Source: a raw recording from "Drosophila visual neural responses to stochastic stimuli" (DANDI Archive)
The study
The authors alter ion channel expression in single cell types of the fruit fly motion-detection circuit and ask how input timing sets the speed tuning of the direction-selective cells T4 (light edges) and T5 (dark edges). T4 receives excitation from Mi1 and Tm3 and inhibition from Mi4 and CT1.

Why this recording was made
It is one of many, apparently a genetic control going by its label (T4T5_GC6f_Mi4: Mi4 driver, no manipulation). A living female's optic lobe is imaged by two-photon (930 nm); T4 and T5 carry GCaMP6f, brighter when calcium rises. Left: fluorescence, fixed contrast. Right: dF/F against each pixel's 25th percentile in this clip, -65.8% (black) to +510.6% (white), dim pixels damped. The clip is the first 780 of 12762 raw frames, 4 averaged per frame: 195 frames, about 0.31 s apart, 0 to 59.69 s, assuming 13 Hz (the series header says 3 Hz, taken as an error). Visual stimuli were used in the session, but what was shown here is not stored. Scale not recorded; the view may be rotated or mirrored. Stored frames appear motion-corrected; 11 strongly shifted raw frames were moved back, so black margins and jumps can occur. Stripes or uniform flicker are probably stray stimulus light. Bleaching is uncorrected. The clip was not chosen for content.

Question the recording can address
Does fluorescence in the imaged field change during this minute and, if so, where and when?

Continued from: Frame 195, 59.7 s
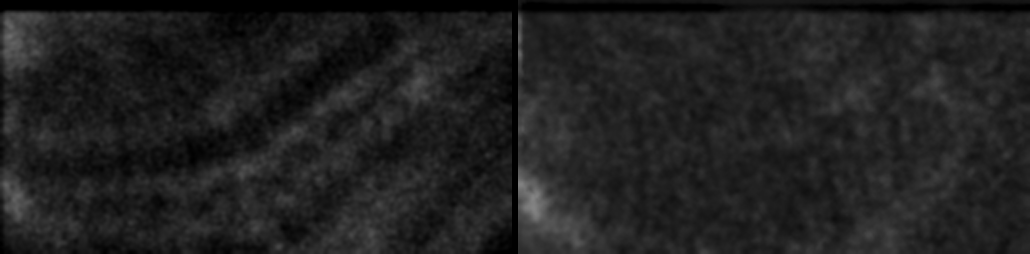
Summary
T4 and T5 compare differently delayed inputs from neighbouring columns, depolarise to motion in their preferred direction and admit calcium, which GCaMP6f reports. In this movie the labelled processes were mostly near rest, interrupted by four strong travelling responses. The first (about 11–14 s) and second (23.4–26 s) advanced along a lower, outer band from one end of the imaged tissue toward the upward-curving side, together with a diffuse zone far across the dark gap. The third (33.5–37 s) and fourth (46.2–49.5 s) ran the opposite way, mainly in two other zones that flank the gap. Each main front took about 2–3 s to cross, and processes behind it usually dimmed within about a second, consistent with calcium clearance and indicator decay. After the second and fourth sweeps some sites stayed bright without travelling. A fifth response probably began at 59.7 s, 48.6 s after the first.

The whole field also brightened and dimmed evenly, probably from stray display light: up at about 8–12 s, down at 22–29 s, up at 32–37 s, down at about 48–53 s, up from 57 s. Other control recordings show much the same course. Sweeps one and three therefore probably followed light edges (T4), and two and four dark edges (T5).

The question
Yes, fluorescence changes, and the movie answers this clearly for the strong responses. At 0 s the field is near baseline. At 24.3 s calcium is high in a lower-band cluster, a patch across the gap and a far-end zone, with quiet tissue between. At 35.1 s and 47.7 s the inner band and tissue across the gap are active instead. At 59.7 s signal rises at one edge. Travel along a nearly stationary gap argues against displacement, and its locality argues against stray light. Another control fly shows sweeps at nearly the same times, reversing in the same order, so a shared stimulus program is very likely the cause. The answer is only partial for weak or widespread changes (2.5, 17, 25–28, 41.5–44, 50–52, 56.6 and perhaps 59.7 s), where shifting focus competes with calcium, and the slow even rises and falls are probably not calcium. The stimulus record itself is missing, and direction tuning of single cells remains unproven.

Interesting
1. Opposite sweeps used different zones, two outer ones for one direction and two beside the gap for the other. These could be the four lobula plate layers, driven two at a time by oblique motion, as diagonal motion does in other work [PMC5047565]. I am confident of the zone difference, less of its meaning, with only two sweeps each way. Repeated bars in known directions and a layer marker would test it.

2. The same zones answered a rising-light and a falling-light phase. T4 and T5 axons of one subtype share a lobula plate layer [PMC6361130], whereas their dendrites lie in separate neuropils [PMC5582866], so the zones across the gap are more likely axon layers than dendrites. Confidence is moderate, because edge polarity is inferred from stray light and the gap-side zone also responded weakly to the first direction. T4-only or T5-only labelling would resolve it.

3. Weak upward-curving activity preceded the first two sweeps and the 59.7 s rise. The first and last lead-ins began as the light rose and came 48.6 s apart, and another control fly repeats its own lead-in at the same interval, so a stimulus source is likely. Which part of the pattern drives these columns is unknown. Aligning the full recording to stimulus times, with blank trials and a calcium-insensitive reference fluorophore, would tell.

